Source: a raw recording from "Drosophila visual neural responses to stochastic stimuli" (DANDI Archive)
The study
The authors imaged neurons of the motion-detection circuit in the optic lobe of living fruit flies during visual stimulation. They manipulated ion channel expression in single cell types to ask how the timing of excitatory and inhibitory inputs bears on the speed tuning of the direction-selective T4 (light edges) and T5 (dark edges) cells.

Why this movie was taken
It is one of many recordings across genotypes, not chosen for what it shows. This female is, by its label, a genetic control: Tm3 driver, no manipulation. T4 and T5 carry GCaMP6f, which brightens as calcium rises (two-photon, 930 nm). Left: fluorescence, fixed contrast. Right: dF/F against each pixel's 25th percentile in this clip, black -39.9% to white +297.1%. The clip covers 0 to 59.69 s, raw frames 1-780 of 12762, four averaged per frame (about 0.31 s at the stated 13 Hz; the series header says 3 Hz, taken as an error). Smoothed by 1 px, enlarged 2x; spatial scale and orientation unknown. Stimulus and its timing are not stored. Stored frames appear already motion-corrected, so black margins and jumps can occur; stripes or uniform flicker are probably stray stimulus light. Bleaching is uncorrected.

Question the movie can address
Does T4/T5 fluorescence change during this minute, and if so where and when?

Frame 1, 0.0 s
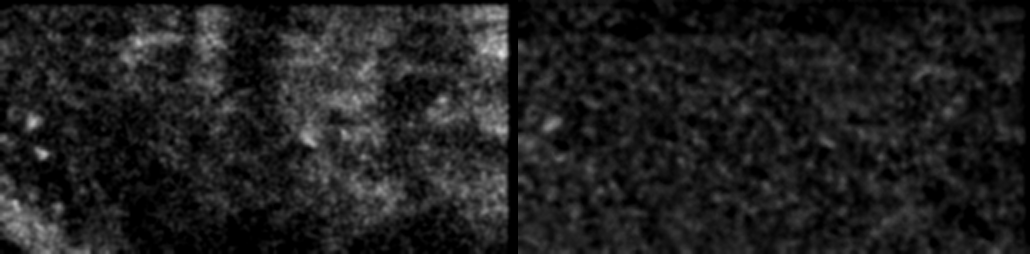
T4 and T5 are the first strongly direction-selective neurons of the fly's motion pathway. From other work, T4 dendrites in the medulla collect moving light-edge signals from Mi1, Tm3, Mi4, Mi9 and others, and T5 dendrites in the lobula collect dark-edge signals from Tm1, Tm2, Tm4, Tm9 and CT1. Each cell compares inputs from neighbouring points in visual space that differ in timing and sign, so it depolarises most when motion runs in its preferred direction. Calcium then enters its processes, including axon terminals sorted by preferred direction into four lobula plate layers. GCaMP6f reports that calcium with a lag of tenths of a second. The wider study shifts input timing to test speed tuning; in this fly Tm3 should be unaltered.

At the start the population sits near its resting calcium level. GCaMP6f marks patchy, broad bands of neuropil, probably bundled T4/T5 processes or terminals, separated by dimmer tissue, but which layer they belong to cannot be told. The dF/F map is almost uniformly low and grainy, close-up included, as expected from photon noise. One compact spot near the edge of the field, matching a bright punctum, stands modestly above its baseline; it could be a terminal or varicosity with raised calcium, but one frame cannot separate that from noise or slight movement.

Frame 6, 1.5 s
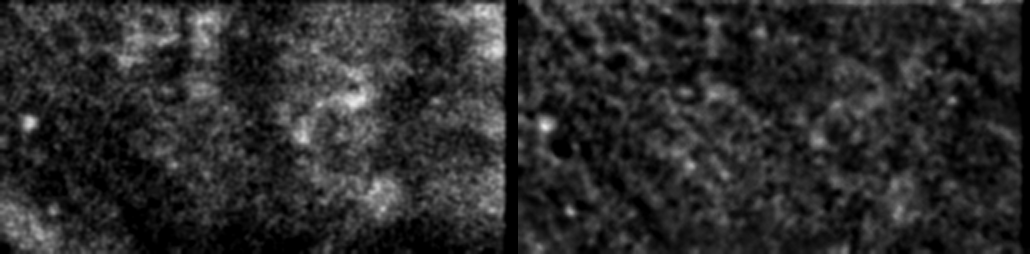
The T4/T5 population stays near resting calcium for most of this interval, then the tissue itself probably moves. Through 1.2 s the GCaMP6f bands hold their brightness and the dF/F map stays low and grainy, so no calcium response stands out. At 1.5 s, one of the two neighbouring puncta at the edge of the field almost disappears, leaving a dark dF/F spot beside a bright one, while patches in the broad central band sharpen and brighten.

Such paired gains and losses, with coarser texture across the whole map, suggest that the brain shifted, partly in depth, bringing slightly different processes into the focal plane. Brain pulsation or a movement by the fly could do this. A small calcium rise in the brightened terminals or varicosities could be mixed in, but GCaMP6f decays too slowly for a punctum to vanish within one 0.3 s frame. The spot noted at 0.0 s faded by 0.9 s and is also best left as possible movement.

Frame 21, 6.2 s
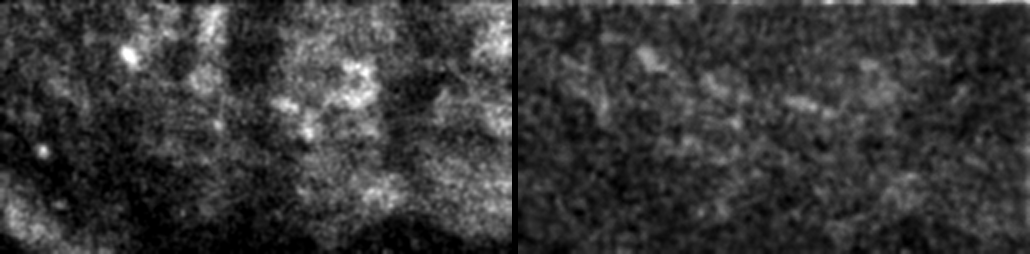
T4 and T5 processes show their first strong calcium rise of this clip at 6.2 s. A weaker one may come before it. The punctum that vanished at 1.5 s is back by 2.5 s, which supports brief brain movement, yet clumps in the central band stay about 50-60% above rest then and return to it only by 4.3 s. So slow a fall, outlasting the displacement, suits calcium clearance, although two puncta still show side by side, so focus may also have differed.

From 5.8 to 6.2 s GCaMP6f climbs across most of the labelled neuropil: more than 100% in a compact patch at one end of the oblique patch, 70-100% in clumps of the central band and in dim tissue between the bands, and about 40% in the oblique patch and the narrow band. The bands keep their positions, and the edge punctum and the corner neuropil beyond it hardly change, so calcium entry fits better than movement or a general change in light. So wide a rise points to broad drive, from the visual scene or from the fly's own state, rather than to one small part of the visual field.

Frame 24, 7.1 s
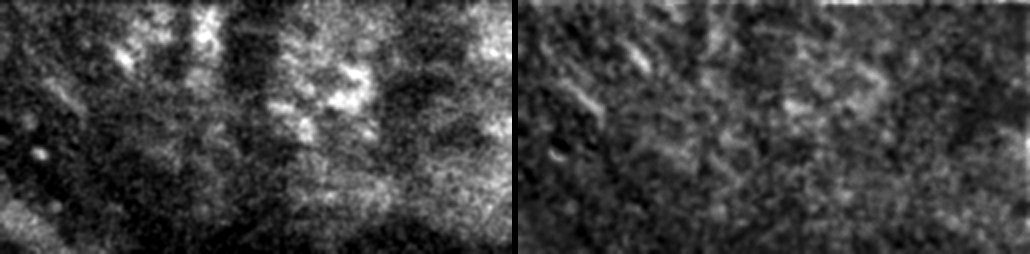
T4 and T5 calcium stays high across most of the labelled neuropil, so the activity that began near 6.0 s is sustained rather than a brief transient. At 6.5 s the compact patch and the clumps of the central band stand about 140% above rest, joined by short, oblique processes and by raised signal in the dim tissue between the bands. The central band as a whole is nearly as high at 7.1 s as at 6.5 s, and the broad neuropil beyond it keeps climbing slowly. GCaMP6f loses much of its signal within a few tenths of a second once calcium falls, so this plateau implies continuing calcium entry.

Movement is mixed in. The short oblique processes fade within one frame, and at 7.1 s the tissue jumps sideways, giving the edge punctum a dark-bright dF/F pair and sharpening texture widely, as at 1.5 s. The narrow band's gain at 7.1 s, and a thin process near that punctum, distinct from 6.8 s, could therefore be newly active or newly in focus.

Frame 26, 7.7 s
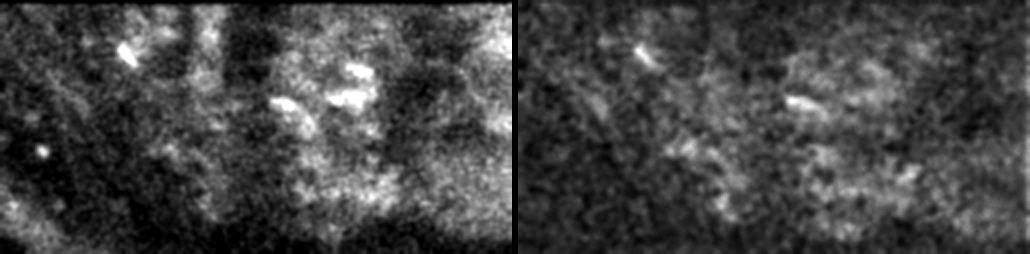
T4 and T5 activity reaches its widest and strongest point of this episode at 7.7 s. The central band averages about twice its resting GCaMP6f signal, its oblique clump and the compact patch rise to roughly 150-170% above rest, and dim tissue deeper in the field is raised by more than 100%. The oblique patch, the narrow band and the broad neuropil beyond the central band are up by about 40-70%. Sites that were already active thus climb a second time while others join them, so the drive is renewed as well as spread.

The edge punctum's dark-bright dF/F pair fades by 7.7 s as the tissue returns to its place, while these gains grow. That favours calcium entry over sideways movement, although a depth shift could still sharpen some processes. The edge punctum and the corner neuropil stay close to rest, so the whole field has not simply brightened. The thin process near that punctum dims over about 0.6 s, which would suit calcium clearance or a gradual loss of focus.

Nearly simultaneous gains over so much of the retinotopic array do not look like one edge crossing it; wide-field motion, or arousal or movement of the fly, are possible causes, but these are guesses.

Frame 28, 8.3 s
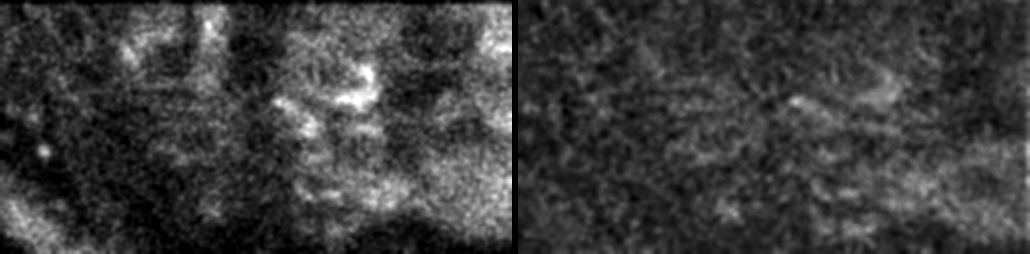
Calcium falls unevenly in the T4/T5 processes that were active at 7.7 s. The compact patch loses GCaMP6f signal in two steps and is about 60% above rest at 8.3 s, and the dim tissue between the bands roughly halves its gain. A decline over about 0.6 s suits calcium clearance and indicator unbinding. The edge punctum holds its place without a dark-bright dF/F pair and the tissue has not shifted, so movement does not explain the fall, though a small loss of focus could contribute.

The oblique clump and the hooked clump of the central band are dimmer by 8.3 s but still about twice their resting signal. The oblique clump appears split by a dark slit at 8.0 s and continuous again at 8.3 s; that is too brief for a structural change and probably reflects local movement or its correction.

The broad neuropil beyond the central band behaves differently. Its signal has climbed step by step since 6.2 s and is greatest at 8.0 to 8.3 s, about 80% above rest, while the other sites fall. These T4/T5 processes may be driven later, or hold their calcium longer.

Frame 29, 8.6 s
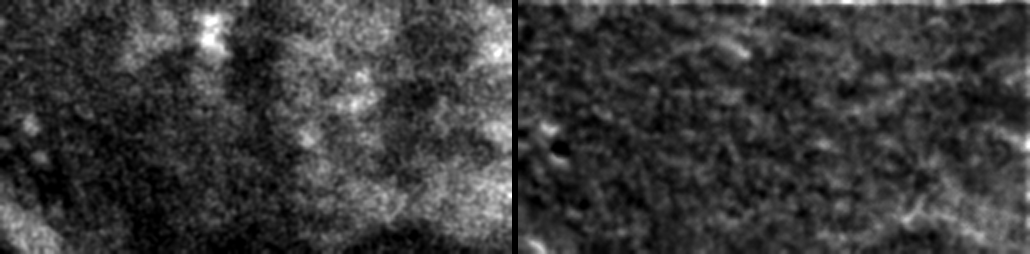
The T4/T5 tissue moves while calcium is falling, so this interval says little about individual sites. Beside the edge, one punctum dims and shifts while its neighbour reappears, giving a strong bright-dark dF/F pair as at 1.5 s, and thin bright lines along neuropil borders and the upper margin fit displacement. In the central band, the crisp oblique and hooked clumps soften within one frame, and their gain over rest shrinks from about 100% to 20-45%. Calcium clearance probably contributes, since these processes were already fading, but the lost sharpness points to a focus change as well. The compact patch returns to its resting level in the same step.

The narrow band near the upper margin does the opposite and brightens. As the shift runs along this band, other parts of it have probably moved into view or focus, although a calcium rise there cannot be excluded. The broad neuropil beyond the central band keeps most of its gain, about 70% above rest, which is easier to explain by calcium remaining in those processes than by the displacement.

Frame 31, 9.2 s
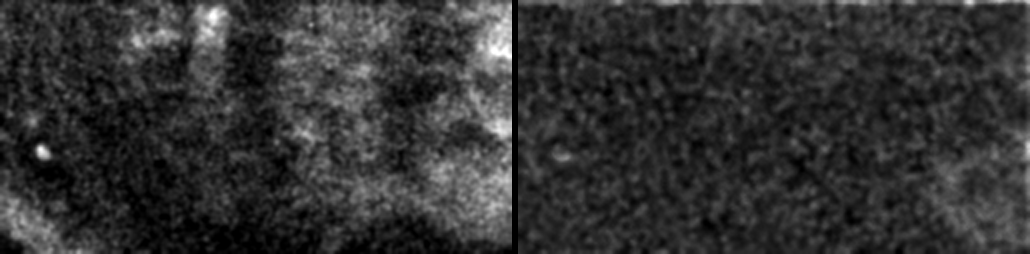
Most T4 and T5 processes are back near resting calcium by 9.2 s, as the brain settles into its usual position. The edge punctum, still displaced with a dark-bright dF/F pair at 8.9 s, is compact and bright again at 9.2 s. The central band is only about 10% above rest by then, and the compact patch, the oblique patch and the dim tissue between the bands are quiet. As these sites were already dimming before the displacement, their return to rest within about 1.5 s of the 7.7 s peak is well within what GCaMP6f clearance allows.

The narrow band is still bright near the upper margin at 8.9 s and fades to about 20% above rest at 9.2 s, in step with the return of focus, so its brightening was probably mostly displacement.

The broad neuropil beyond the central band remains about 60% above rest after the tissue is back in place. Residual tilt becomes a poor explanation; these T4/T5 processes probably still hold calcium, having risen later and more slowly than the rest.

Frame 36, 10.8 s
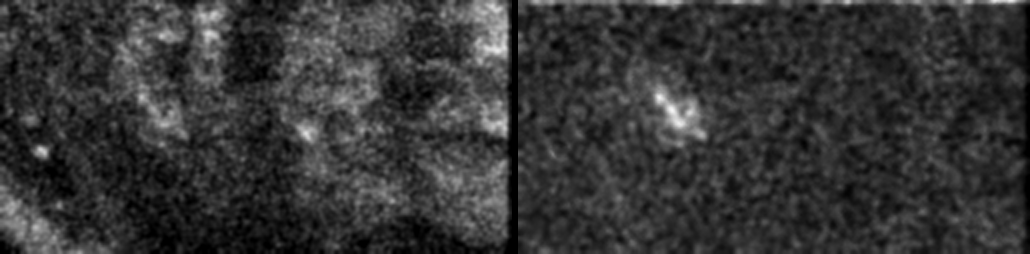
T4 and T5 processes fire in sequence here. A small clump rises out of dim tissue between the edge punctum and the central band at 9.8 s and peaks at 10.2 s, more than twice its resting signal above rest. It is fading at 10.5 s, when a separate, weaker cluster appears closer to the compact patch; by 10.8 s an oblique, branched clump there is strongly raised and the first has gone.

The edge punctum stays in place without a dark-bright dF/F pair and the tissue does not shift, so local calcium entry fits better than brain movement. The first clump falls to about a fifth of its peak in one frame and to rest in two, so GCaMP6f in these processes can clear within about half a second.

During the same steps an even background glow strengthens over the whole field, unlabelled tissue included. If it is stray light from the stimulus, the screen is getting brighter, and a bright edge crossing neighbouring retinotopic points would explain both the glow and the stepwise activation; T4 would then be the responder. That is an inference, as the stimulus is not recorded. The broad neuropil's leftover signal fades between 9.2 and 10.8 s, as lingering calcium would.

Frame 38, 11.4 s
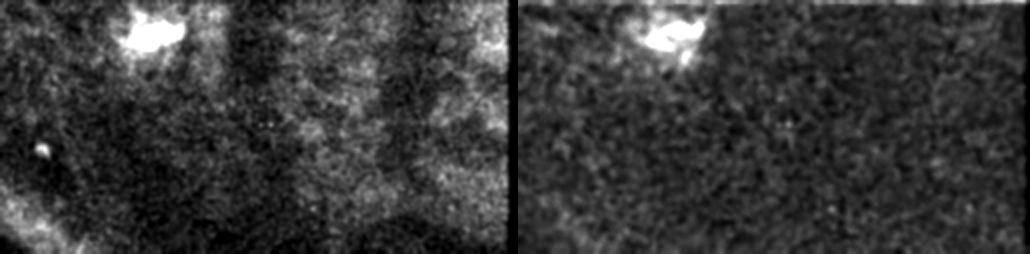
T4 and T5 processes next to the oblique clump take up calcium strongly, in the largest response so far. As that clump fades at 11.1 s, a patch on its side nearer the upper margin begins to brighten. By 11.4 s the patch has become an intense, lobed cluster whose dF/F exceeds the map's +297% limit, so its true peak cannot be read. The edge punctum holds its position and the distant neuropil does not join in. A gain this large and confined fits calcium entry into several closely packed terminals or branches far better than brain movement.

The handover continues the sequence noted at 10.8 s. Each site falls over two or three frames as the next one rises, which ordinary GCaMP6f clearance can explain, and the neighbouring narrow band stays close to rest. An edge moving across neighbouring retinotopic points would suit this, with the oblique stream of processes responding and the adjoining band not, as expected if the two prefer different directions. Different retinotopic positions would also explain it. A thin, bent process near the edge punctum brightens at 11.1 s and is nearly lost by 11.4 s, either a brief calcium signal or a passing focus shift.

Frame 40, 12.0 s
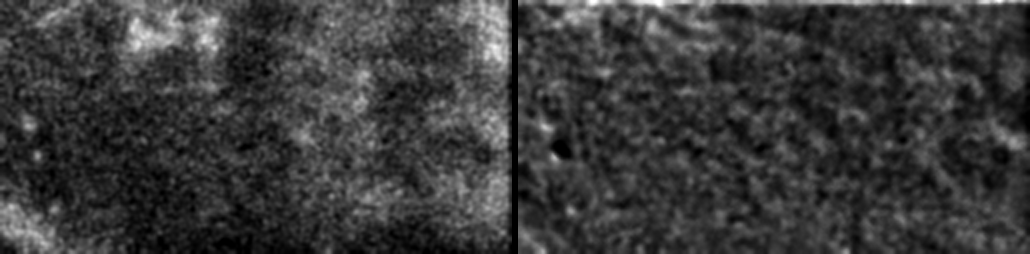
The active T4/T5 cluster holds high calcium for one more frame, then its signal falls while the brain moves. At 11.7 s GCaMP6f still exceeds the dF/F limit there, but the cluster has become forked and its strongest part has reached the upper margin. Neighbouring terminals or branches have probably joined in, and the active front may be leaving the field. The edge punctum and the rest of the tissue are almost in place at this time.

By 12.0 s the cluster is two modest clumps, still about 60% above rest. The edge punctum dims and shows a dark-bright dF/F pair, and texture coarsens across the map, as in earlier displacements. Losing most of the signal in one frame resembles the falls of the earlier sites in this sequence, which happened without movement, so calcium clearance and GCaMP6f unbinding may account for much of it; displacement adds an unknown share. The background glow also steps up to a new level, which would fit the screen becoming fully bright. No new site of activity is clear beyond the movement.

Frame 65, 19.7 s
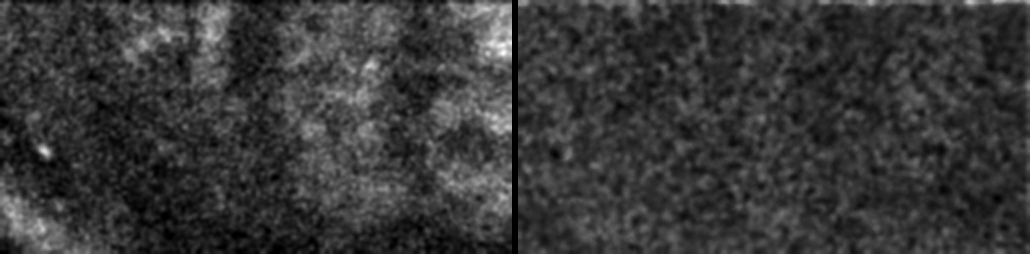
T4 and T5 processes return to rest by 12.6 s and show no clear new response through 19.7 s. The brain is back in its usual position from 12.6 s, when the site that exceeded the dF/F limit at 11.7 s is already within a few per cent of its resting signal. Its calcium signal therefore cleared within about 0.9 s, which GCaMP6f decay can accommodate.

The even background glow stays at a steady, high level throughout, about a third of the central band's own resting signal, and lifts dF/F most in sparsely labelled tissue. As it is equally strong away from labelled processes, it is probably stray light rather than calcium. If it reports a bright, unchanging screen, the silence makes sense: direction-selective cells answer moving edges, not steady light. Transients lasting under a second could still be missed where they are weak. The edge punctum's slight gain at 18.5 s and dimmer, elongated form at 19.7 s are isolated, so small movement is as likely as calcium.

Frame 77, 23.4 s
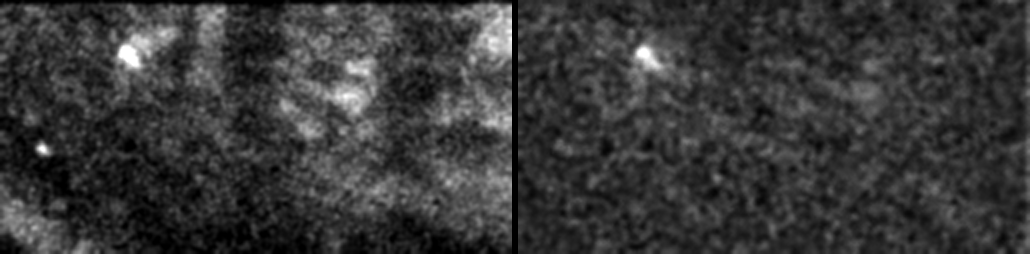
T4 and T5 processes become active in sequence again from about 22.2 s. After small image shifts at 20.6 to 21.5 s, a weak spot rises at 22.2 s in dim tissue between the edge punctum and the central band, where the 10.2 s response began, together with the deep part of the central band, which is clearest at 22.5 s. Faint activity lies nearer the upper margin at 22.8 s, and by 23.1 s the next stretch of dim tissue and the upper clumps of the central band are raised by about 40-70%. At 23.4 s a compact spot with a short tail, at the end of the oblique patch, jumps to about 170% above rest.

The edge punctum stays in place and no dark spot accompanies these gains, so local calcium entry fits better than movement. The order repeats the path toward the upper margin seen at 9.8 to 11.4 s, which makes random local drive less likely.

This time the background glow is weakening, having begun to fall near 20.5 s. If it reports the screen, a dark edge is now crossing, so T5 would be the likelier responder, and the central band, silent at 9.8 to 11.7 s, would be responding to darkening.

An earlier gain at the far edge, strongest at 21.5 s, coincides with a shifted image margin, so it is weak evidence for calcium.

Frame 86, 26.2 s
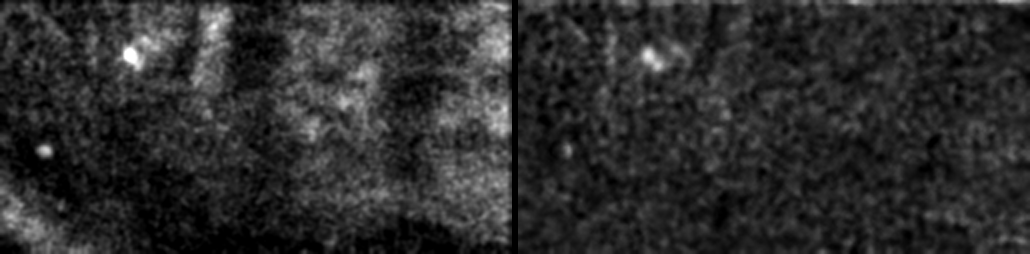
T4 and T5 stay active for about two more seconds, in more places than the bright spot near the upper margin. The spot dips between 23.7 and 24.0 s, when the edge punctum also dims and gains a bright crescent, so a slight focus change may contribute. It recovers at 24.3 s, is strongest at 24.6 s at about 190% above rest, stays above 150% until 25.8 s and weakens into two modest lobes by 26.2 s. So long a plateau needs sustained or repeated drive, since GCaMP6f alone would decay sooner.

The central band is clearly active too: its clumps reach about 60-90% above rest at 24.0 to 24.6 s, and the signal advances along the band toward the upper margin before fading by 26.2 s. The narrow band beside the active site follows more weakly, about 60% above rest at 24.9 s, with the dim tissue between. The tissue does not shift during these gains, so calcium fits better than refocusing.

The background glow falls steeply over the same period. If it is stray stimulus light, a dark edge or general darkening is driving these processes, as expected of T5. At 26.2 s, thin lines suggest renewed small movement.

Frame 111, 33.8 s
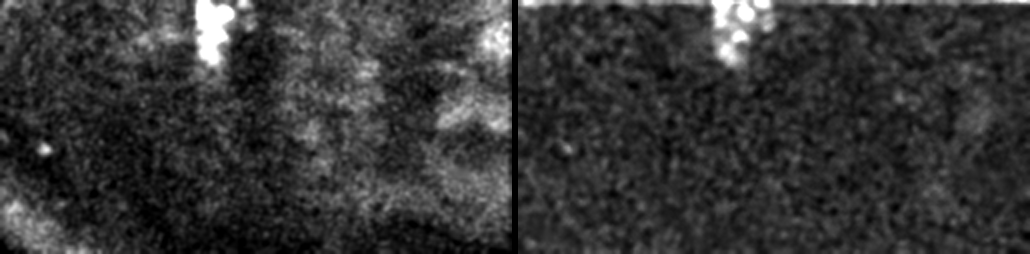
T4 and T5 processes in the narrow band beside the previous site take up calcium strongly at 33.5 to 33.8 s. Before that the earlier compact spot returns to rest only by 28.9 s, then probably becomes active again, standing about 50-65% above rest from 29.5 to 31.7 s and quiet by 32.6 s. The tissue is still and other sites are unchanged then, so this looks like renewed local calcium entry rather than refocusing. Everything else is quiet.

The background glow, lowest at 28 to 31 s, begins to strengthen at about 32 s. The corner neuropil beyond the edge punctum brightens at 32.9 to 33.2 s. The narrow band then responds first against the upper margin at 33.5 s, and by 33.8 s several beaded lobes, probably packed terminals or varicosities, reach the dF/F limit farther along it, so their true peak cannot be read. The edge punctum stays compact and no paired dark spot appears, which argues against brain movement.

If the glow reports the screen, a bright edge is entering, now from the upper-margin end of this map. The oblique patch, which answered the opposite progression at 11.4 s, stays near rest. In the lobula plate T4/T5 terminals form four layers with different preferred directions (PMC5047565), so the two streams may lie in oppositely tuned layers; different retinotopic positions are the alternative.

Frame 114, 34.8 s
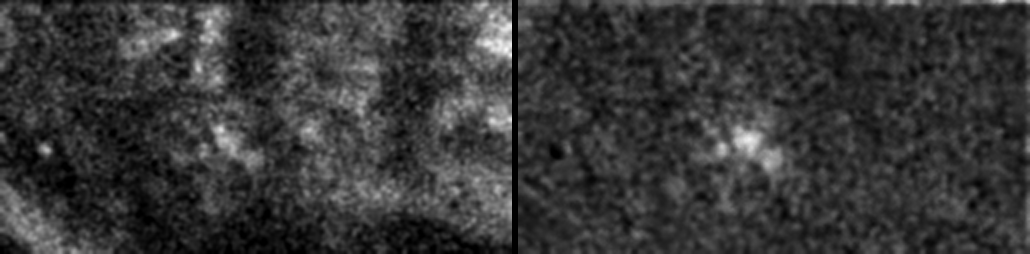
T4 and T5 processes probably fire one after another along the narrow band, as drive passes across neighbouring points in visual space. At 34.2 s the strongest calcium signal lies deeper in the band, away from the upper margin, and a faint spot appears beyond its end. By 34.5 s GCaMP6f is raised at the band's end and in a curved process beyond it. At 34.8 s a clump farther along, in tissue that is dim at rest, carries the main response, while the band is nearly at baseline.

Sites fall behind the front as new ones rise, so successive activation of small columnar cells fits better than calcium spreading within one cell. The edge punctum stays nearly in place, with only a small dark dF/F spot at 34.8 s, so bulk movement cannot explain this progression. Falls within about 0.3 to 0.6 s are steep but match those of the 9.8 to 11.4 s sequence.

That sequence ran the opposite way, toward the upper margin, through the neighbouring oblique stream. The background glow strengthens in both. Bright edges moving in opposite directions past T4 cells of two differently tuned groups would explain the reversal and the change of stream together, though the stimulus remains a guess.

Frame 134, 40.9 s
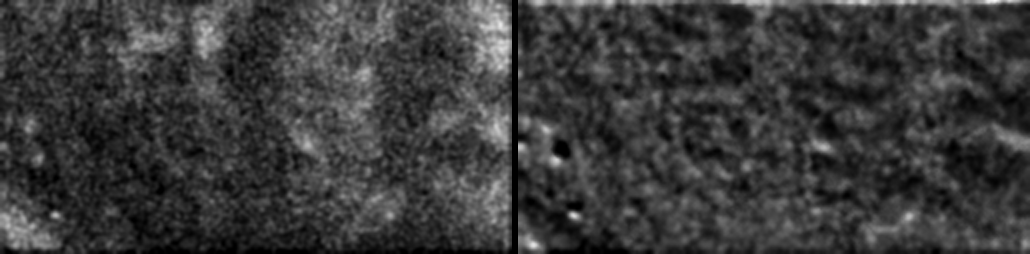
T4 and T5 activity passes to one more site and then ends. At 35.1 s, as the 34.8 s clump fades, a diagonal strip of dim tissue still deeper in the field is raised to about twice its resting signal, so the front has moved on along the same path. It is nearly gone at 35.4 s and no site stands out at 35.7 s. The edge punctum is compact and in place, so these losses fit calcium clearance and GCaMP6f unbinding. That the sites nearly vanish at rest suggests low resting calcium, though sparse labelling there would look similar.

The population then stays near rest through 40.6 s, with no local gain above noise. The background glow continues to rise to about 37 s and then holds steady. A bright, unchanging screen would leave these motion-sensitive cells without effective drive, just as in the lull after 12.6 s. Faint streaks and a weak second punctum at 36.9 s suggest slight movement.

At 40.9 s the brain shifts substantially: the edge punctum gives way to fainter spots with strong dark-bright dF/F pairs, and thin lines follow neuropil borders. The small central-band gain is therefore not good evidence for calcium.

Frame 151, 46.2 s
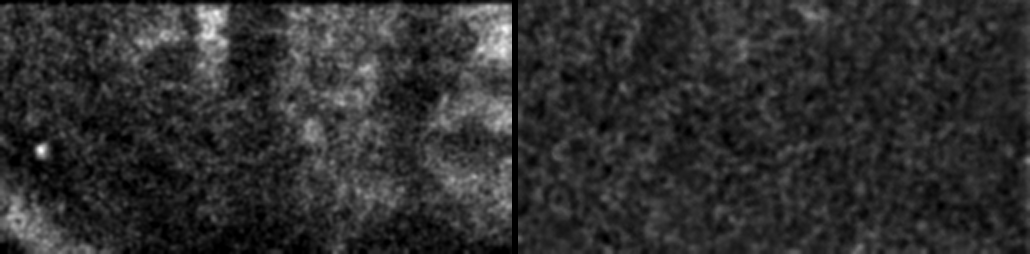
T4 and T5 processes stay near rest until about 45.5 s, then the narrow band responds again. The brain first settles after its shift at 40.9 s: the edge punctum is still faint at 41.8 s, partly recovered at 42.8 s and compact and bright from 43.7 s, and the changing black margins fit correction of a sizeable displacement. The small central-band gain and the bright line in the far neuropil are gone by 41.8 s, which supports movement rather than calcium as their source.

At 45.8 s GCaMP6f brightens in the narrow band against the upper margin, and at 46.2 s the gain has moved deeper along it. It averages about 35% above rest over the band, far weaker than at 33.8 s but well above noise. The tissue is still and the oblique patch does not respond, so local calcium entry fits better than movement.

The background glow, steady until about 44 s, is now weakening. If it reports the screen, a dark edge is entering from the same end as the bright edge near 33.5 s, and T5 processes sharing the narrow band's preferred direction may be answering. The weaker gain could mean that they are fewer in this plane or less strongly driven.

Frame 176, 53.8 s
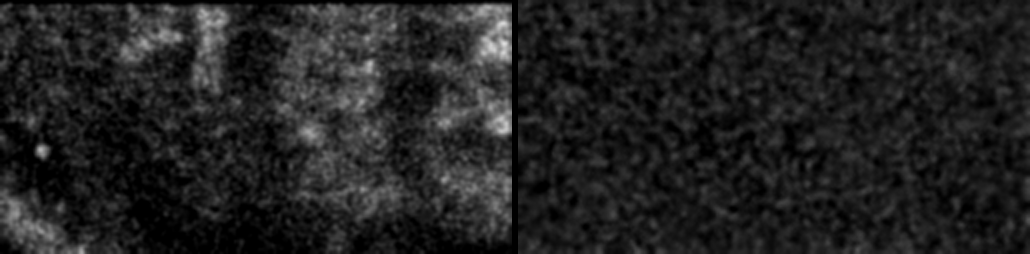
T4 and T5 processes finish a weak sequence along the narrow band by about 47.1 s and then stay at rest. At 46.5 s the active spot lies at the band's deep end, and at 46.8 s it is in the dim tissue just beyond, about 35% above rest, while the band behind it dims. This repeats the path away from the upper margin seen at 33.5 to 35.1 s, at roughly the same pace. The edge punctum stays in place, so a moving front of calcium entry fits better than displacement. From 47.4 s no site rises clearly above noise, although the narrow band, its oblique neighbour and the central band are all in focus, so lack of effective drive explains the silence better than lost focus. Weak sub-second transients could be missed.

The background glow goes on falling until about 49.5 s and stays at its lowest afterwards. The loss is about the same in labelled and unlabelled tissue, which points to less stray light rather than to calcium leaving the cells; bleaching would take more from the brighter neuropil. A dark edge followed by a dark, unchanging screen would account for the sequence, its T5-like timing and the lull.

